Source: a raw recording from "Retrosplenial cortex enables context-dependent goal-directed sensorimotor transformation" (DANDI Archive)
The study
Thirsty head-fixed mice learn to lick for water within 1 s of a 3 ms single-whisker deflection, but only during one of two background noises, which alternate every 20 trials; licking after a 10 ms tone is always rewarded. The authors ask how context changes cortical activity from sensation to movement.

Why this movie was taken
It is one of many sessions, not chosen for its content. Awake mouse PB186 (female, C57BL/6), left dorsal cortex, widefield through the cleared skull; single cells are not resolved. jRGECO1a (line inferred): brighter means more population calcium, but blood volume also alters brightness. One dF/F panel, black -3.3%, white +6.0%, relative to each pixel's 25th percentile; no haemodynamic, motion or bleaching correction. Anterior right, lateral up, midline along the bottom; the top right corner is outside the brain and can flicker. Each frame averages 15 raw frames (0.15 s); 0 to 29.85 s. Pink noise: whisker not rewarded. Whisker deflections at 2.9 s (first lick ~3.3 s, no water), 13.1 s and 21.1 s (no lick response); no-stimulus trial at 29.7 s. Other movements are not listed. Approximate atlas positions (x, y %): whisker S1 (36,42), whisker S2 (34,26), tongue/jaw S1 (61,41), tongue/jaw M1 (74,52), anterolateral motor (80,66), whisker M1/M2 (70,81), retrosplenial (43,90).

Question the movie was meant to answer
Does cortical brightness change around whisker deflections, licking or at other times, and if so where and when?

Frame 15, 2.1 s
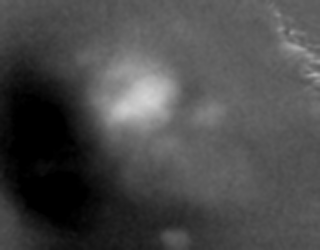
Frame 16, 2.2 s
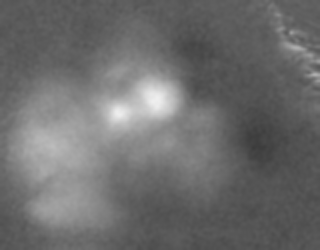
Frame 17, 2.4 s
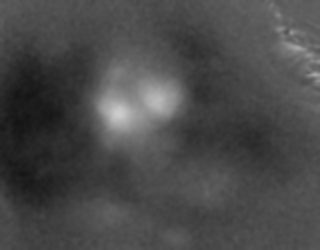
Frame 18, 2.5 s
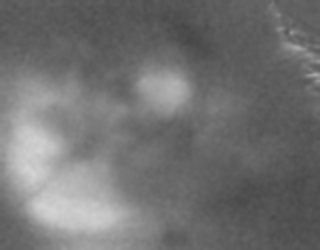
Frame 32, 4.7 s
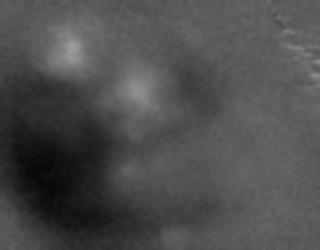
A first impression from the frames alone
Posterior cortex flips between shared activity and deep quiet in separate bouts. Frames: in three bouts (about 1.8-2.5, 4.8-5.9 and 17.2-18.3 s) posterior calcium reverses in nearly successive 0.15 s steps, with troughs at or below -3.3% although zero is already each pixel's 25th percentile. Between bouts the same area stays steadily active for seconds (13.5-15.3 s). Knowledge: bouts of about 5 Hz are reported in mouse visual and retrosplenial cortex (PMC12894671), and blood volume is too slow for such reversals. Inference: the cortex enters and leaves a discrete oscillatory mode, possibly at low engagement. Averaging at 0.15 s may alias a faster rhythm, so the apparent 3 Hz is not reliable. The unexplained points are why this happens during a task and whether the bouts predict the next response: one ends just before the first deflection.

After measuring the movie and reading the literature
Posterior mouse cortex shows brief on-off bouts
In three spells of about a second, the probable visual cortex of one awake mouse switched between brighter and darker nearly every 0.15 s, which most likely reflects an already described 3-6 Hz rhythm, although a true rhythm could not be proven at this frame rate.

What cannot be decided here comes first. A rhythm needs a spectrum from the 100 Hz frames, and low engagement needs pupil, whisker or outcome data; none was available. The substitute tests for rhythm, longest run and total alternating steps, did not exceed surrogates with the same spectrum (p=0.15 and 0.66).

What is seen is nevertheless clear. All three named bouts are in the pixels: posterior brightness reverses at nearly every 0.15 s step for 5, 7 and 8 steps. The reversing patch covers 3-4 mm2 of probable visual cortex. In the calm period at 13.5-15.3 s reversals are six to nine times smaller. The medial band is coupled during bouts (r 0.72-0.92), but at the listed retrosplenial position only one four-step run occurs.

Processing is unlikely to have made the reversals. The corner outside the brain barely moves, and two tdTomato clips contain no visual runs and about one sixth of the reversal amplitude. Averaging 15 frames can distort frequency and shrink amplitude: in simulation, 3-4 Hz signals reverse on 80-95% of steps, 5 Hz on 50%, and 10 Hz is nearly erased; the bouts show 80-88%. They were chosen for alternating, so this favours, not proves, about 2.8-4 Hz. The percentile zero and clipping make 'deep quiet' unsafe, and the graded envelope does not support a discrete mode.

Repeats are limited. One of three other calcium movies, PB173, shows posterior runs, but fewer steps than its surrogates and with a motion correlation of 0.49. The same mouse's other session and PB175 show none.

The best explanation is synchronised posterior activity of the known 3-6 Hz family (about 0.65), with irregular up/down-like fluctuation the main rival. Reversals are stronger at low posterior brightness in two of four calcium movies (rho -0.55 and -0.41) but not in the other two. Cause and mechanism are untested.

The nearest paper opened, PMC12894671, reports spontaneous V1 bouts near 5 Hz and visually evoked bouts shared with retrosplenial cortex. PMC7758730 reports widefield calcium 3-6 Hz power during tasks, higher before misses and with small pupils, so its presence in a task is not surprising. The source-paper passages searched do not describe such bouts; its figures were not viewable. What remains new is only that single bouts can be seen in these raw movies.

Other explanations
1. Irregular up/down-like or drowsy fluctuations, no true rhythm (0.25): for: surrogate tests for runs not passed, low mean in bouts 2 and 3; against: simulated random switching reverses less often, but only one simple model was tried and bouts were selected.
2. Movement or illumination flicker (0.05): against: corner gain <=0.01, envelope-motion rho -0.13, p=0.49 here; near-median edge motion in bouts 2 and 3. For: bout 1 has raised edge motion (0.219 against median 0.118), and PB173's reversals correlate with motion at 0.49, so movement-linked activity cannot be excluded there.
3. Blood volume (0.03): tdTomato traces move slowly or brain-wide with no runs. Only two control clips, from other mice.
4. Visual drive or light flicker (0.03): none recorded; absent in two other calcium clips; not tested directly.
5. Averaging or alias of a faster rhythm (0.05): see simulation; 5 Hz would give a four-frame cycle, 10 Hz would be nearly erased.

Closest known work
NEAREST: PMC12894671 (opened by passages): widefield voltage imaging in awake head-fixed mice; spontaneous bouts near 5 Hz in V1 (median about 0.5 s), and visually evoked bouts shared only with retrosplenial cortex. Same: posterior location, bout form, duration scale. Differs: voltage, no task, about 5 Hz against an apparent 2.8-4 Hz; retrosplenial sharing is not firmly seen here.
PMC7758730 (opened by passages): widefield GCaMP in decision tasks; 3-6 Hz power in visual, somatosensory, retrosplenial and motor cortex rises before misses and with small pupils; muscimol cuts it to 18.7%. Same: calcium, task, band. Differs: power averages, global with the largest effect in somatomotor cortex, not individual posterior bouts.
PMC8018737 (abstract only): 5 Hz V1 oscillations after visual familiarity. PMC9376099 (abstract only): visually evoked 3-6 Hz feedback waves. PMC5444194 and PMC8815448 could not be opened: leads only.
LEFT AS NEW: only that single bouts are visible in raw jRGECO1a movies during a whisker task.

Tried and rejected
- Run length and total alternating steps as proof of rhythm: p=0.15 and 0.66 here, 0.97 in PB173. Rejected. Phase-randomised surrogates keep the bursts' own fast power, so this is a non-detection, not disproof.
- Energy clustering as proof: beyond surrogates in most traces, tdTomato included, so it shows only uneven timing.
- Discrete two-state mode: envelope graded.
- Low level as a general marker: 2 of 4 calcium movies; one tdTomato control shows the opposite sign (rho +0.38, p=0.02).
- Travel from visual to retrosplenial cortex: zero lag is largest, but 0.15 s cannot resolve it.
- Posterior exclusivity: the other PB186 session alternates in jaw and whisker boxes, though its jaw clustering is not beyond surrogates (p=0.13).

